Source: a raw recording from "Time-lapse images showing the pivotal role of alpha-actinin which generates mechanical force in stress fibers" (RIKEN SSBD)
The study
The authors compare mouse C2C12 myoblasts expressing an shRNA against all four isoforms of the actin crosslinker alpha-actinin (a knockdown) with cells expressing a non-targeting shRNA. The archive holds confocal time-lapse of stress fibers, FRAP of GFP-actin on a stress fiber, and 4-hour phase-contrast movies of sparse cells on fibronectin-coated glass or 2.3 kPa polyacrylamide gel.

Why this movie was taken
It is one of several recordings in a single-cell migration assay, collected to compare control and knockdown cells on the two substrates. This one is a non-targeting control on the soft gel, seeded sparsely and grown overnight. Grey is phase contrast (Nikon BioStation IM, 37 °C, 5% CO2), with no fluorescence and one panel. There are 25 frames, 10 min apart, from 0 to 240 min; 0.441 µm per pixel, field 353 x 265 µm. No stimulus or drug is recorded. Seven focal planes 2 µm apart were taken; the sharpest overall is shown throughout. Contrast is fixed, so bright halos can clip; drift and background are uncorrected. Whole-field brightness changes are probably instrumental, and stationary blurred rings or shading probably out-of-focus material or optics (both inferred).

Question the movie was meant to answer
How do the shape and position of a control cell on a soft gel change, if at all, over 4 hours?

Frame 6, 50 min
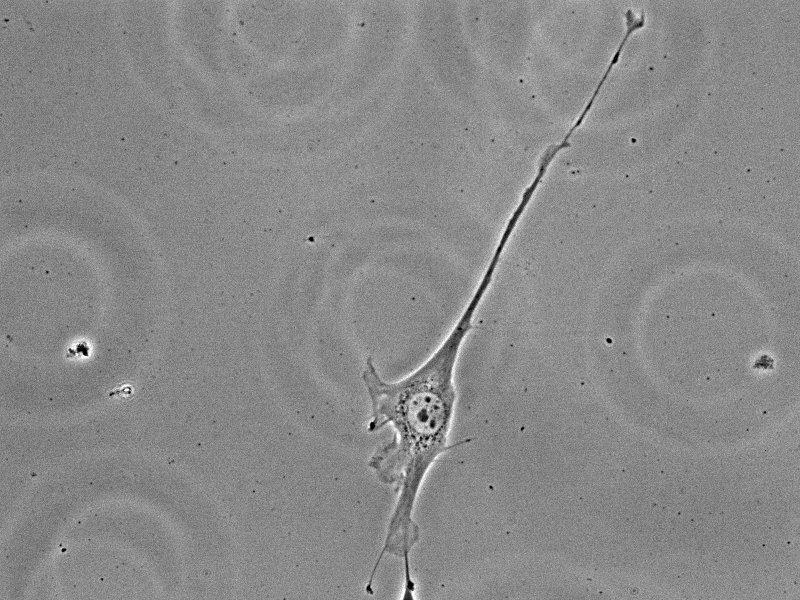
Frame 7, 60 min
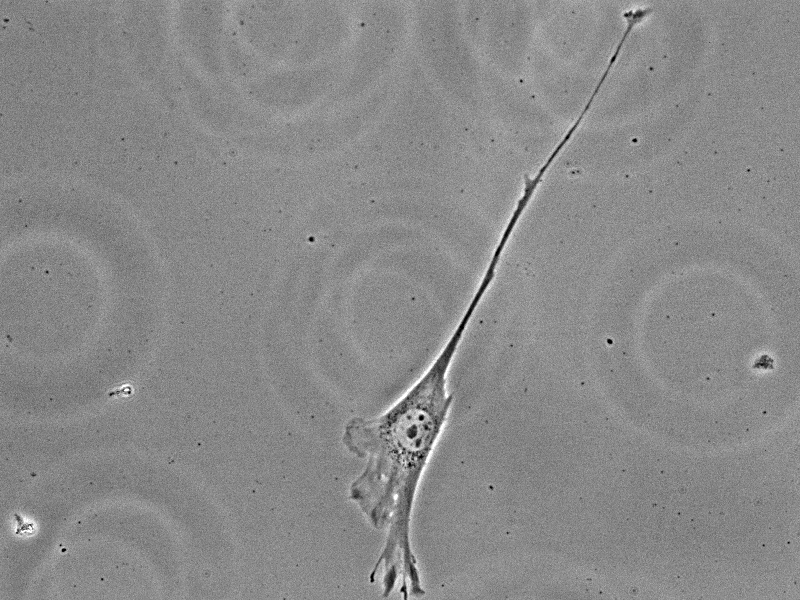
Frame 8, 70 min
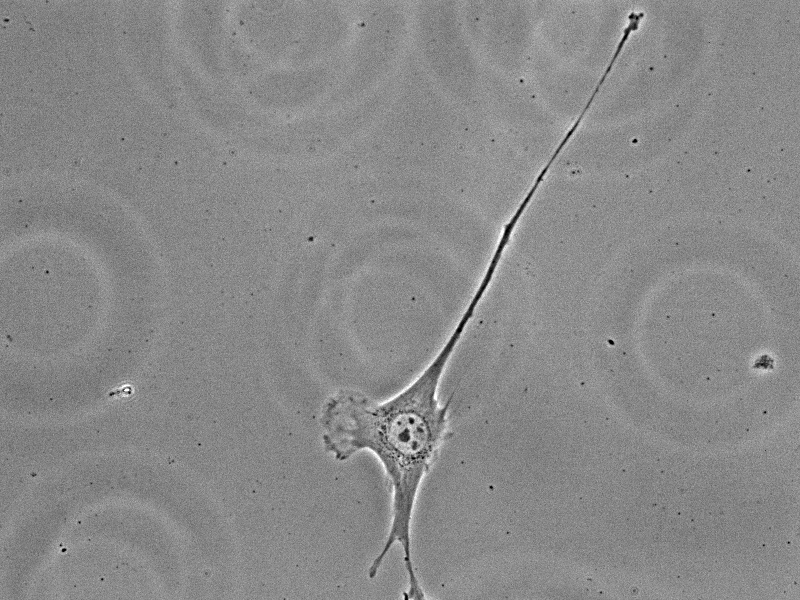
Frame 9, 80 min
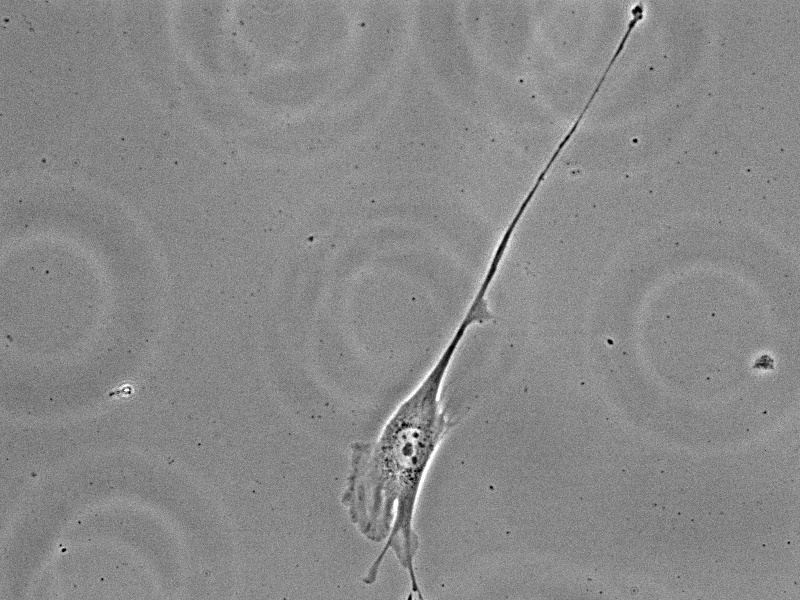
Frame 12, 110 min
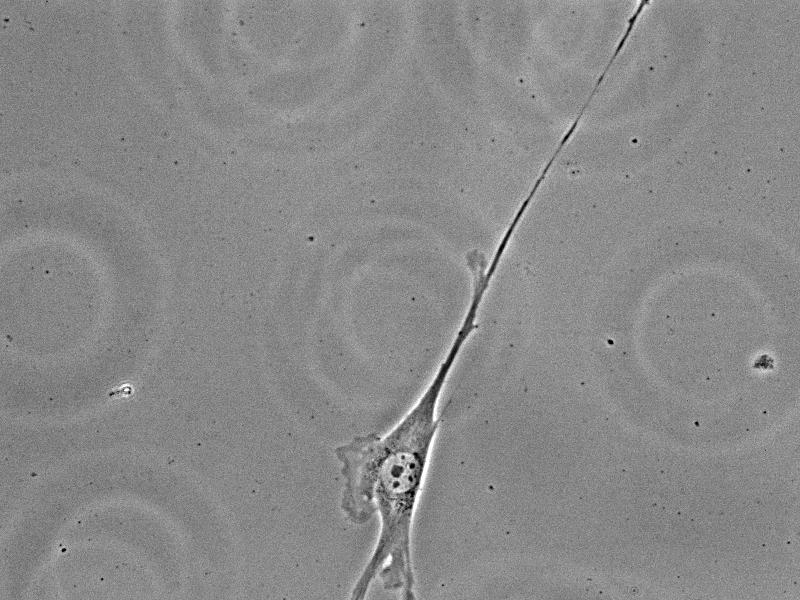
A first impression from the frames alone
One flank keeps the right to protrude for about 3 h although no single lamella survives. Seen: both flanks protrude from 0 to 40 min. From 50 to 220 min nearly every large body lamella (60, 70, 80, 110, 130, 150-160, 190, 200, 220 min) arises on the same flank, while the other keeps a smooth edge with only short spikes or faint ruffles. The quiet flank makes lobes again only at 230-240 min. The notes say that no lasting front formed, but a lasting side did, so side choice outlived each lamella many times over. Established: crosslinked actin bundles along a cell edge can suppress protrusion locally. Inference: a contractile bundle or RhoA zone along the quiet edge may store a sideways polarity at right angles to the cell's long axis, or the active side may keep a Rac or adhesion bias. The movie cannot separate these.

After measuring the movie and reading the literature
One cell side protrudes for three hours
In one muscle-precursor cell on a soft gel, sheets of membrane kept forming on the same side of the cell body for nearly three hours while the edge opposite stayed almost quiet; why is untested, and a like-for-like repeat was not found in five other movies.

What is missing comes first. No test of cause could be run: there is no actin, myosin or GTPase signal, no edge cutting, and only one other cell could be measured, which went against generality. The probable source paper (PMC9958379) could not be opened.

What is seen: one cell in one movie lies between a long upper process and lower legs. For 40 min it throws thin sheets from both sides of the nucleus. From 50 to 220 min large sheets arise only on the image-left of the body; the right carries spikes, a faint ruffle and a thread. At 230-240 min small lobes return on the right. New area averaged 130 (left) and 158 (right) um2 per interval in frames 2-5, then 239 and 17 um2 in frames 6-23, left ahead in 18 of 18 intervals, or 17-18 across settings. Drift is negligible. A single fixed plane, without projection, shows right lobes early and late, so data handling is an unlikely cause; ten-minute sampling could miss brief ones.

Several results narrow this. Small ruffles do form on the right of the upper process and lower leg. From about 180 min far-left areas overlap by 0.24-0.62 in 6 of 7 steps: one arm with changing tips, not fresh choices. Serial correlation within the record is weak (+0.24). The body moved 60 um along its axis and 2 um sideways, so the active side did not steer it.

The favoured cause is a taut edge: from 90 min the quiet border is straight to about 1 um in most frames. Against this, silence began 30-40 min earlier, the edge is not consistently concave, and lobes returned while it was still nearly straight. Signalling or adhesion memory would look the same, and chance in a cell chosen afterwards cannot be dismissed. A gradient is less likely because both flanks worked early and late.

It did not repeat like for like in 0 of 5 other movies' terms: none showed it. The one measured control cell (NT 0204_9) favoured left in 3 intervals, right in 2, neither in 1; a knockdown cell protruded on both sides by eye. Quiet smooth edges appear by eye in one control and one knockdown cell, so a role for alpha-actinin is unsupported.

The nearest paper opened, PMC12527913, links edge curvature to protrusion in epithelia. What remains is a single example of a three-hour flank bias in a lone myoblast.

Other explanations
1. Signalling or adhesion memory on the active side (Rac, former lamella contacts), about 25%. For: same-side renewal that moves with the nucleus; it also fits silence preceding straightness. Against: weak serial correlation within the run, and the late part is one arm. No biosensor, so untested.
2. Chance persistence in one cell chosen after watching, about 15%. Fair independent choices over 8-10 renewals give 0.002-0.008 for a one-sided run (either side), but renewals are correlated, the event count is by eye, and cell and interval were chosen afterwards.
3. Gel or fibronectin gradient, about 10%. Not excluded; weakened because both flanks worked at 0-40 min, the right worked again at 230-240 min, and the left site moved about 50 um over the gel.
4. Drift, focus plane, sampling or segmentation, <2% for the large asymmetry; brief right lobes between frames could still be missed.
5. RhoA zone on the quiet edge: a molecular form of the favoured explanation, untested.

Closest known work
- PMC12527913 (opened, passages), nearest: epithelial gap edges form lamellipodia at convex edges and contractile purse strings at concave edges. Same: edge shape predicts protrusion or quiet border. Differs: collective epithelium, imposed geometry, no hours-long side bias in a single cell. Left as new: one lone elongated myoblast keeping a flank bias for about 3 h; mechanism unproven.
- PMC5436877 (opened, passages): melanoma lamellipodia persistent, random or oscillating, modelled by GTPase competition with matrix feedback. Same: persistent bias from feedback. Differs: patterned substrate, bias along the long axis.
- PMC3914813 (opened, passages): model of transient lamellipodia that recur and retract in all directions. Differs: no side bias.
- PMC13015316 (opened, passages): neutrophil persistence from temporal organisation of short protrusions, with bundled rear myosin. Differs: front-rear, 3D/in vivo.
- PMC8595366 (search opening only): myosin II limits repolarisation at the HL60 rear. Differs: front-rear.
- PMC7374753 (search opening only): perpendicular lateral protrusions on fibres. Differs: 3D fibres.
- PMC11347286 (opened, passages): stress-fibre crosslinking review; no flank bias in passages read.

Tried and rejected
Drift, brightness, and threshold or window dependence checked and rejected as causes. Area beyond a fixed distance was dropped as main score because halo and axis tilt inflate the right late on. A first segmentation missed faint lamellae and was replaced. Net sideways travel toward the active flank: tested, not found. Steady serial memory within the run: weak. Concavity of the quiet edge: not supported, sign mixed. NT 0204_9 frames 2-4: rejected, merged mask. KD 0207_5 daughters not scored because their active side is the front opposite a tail.

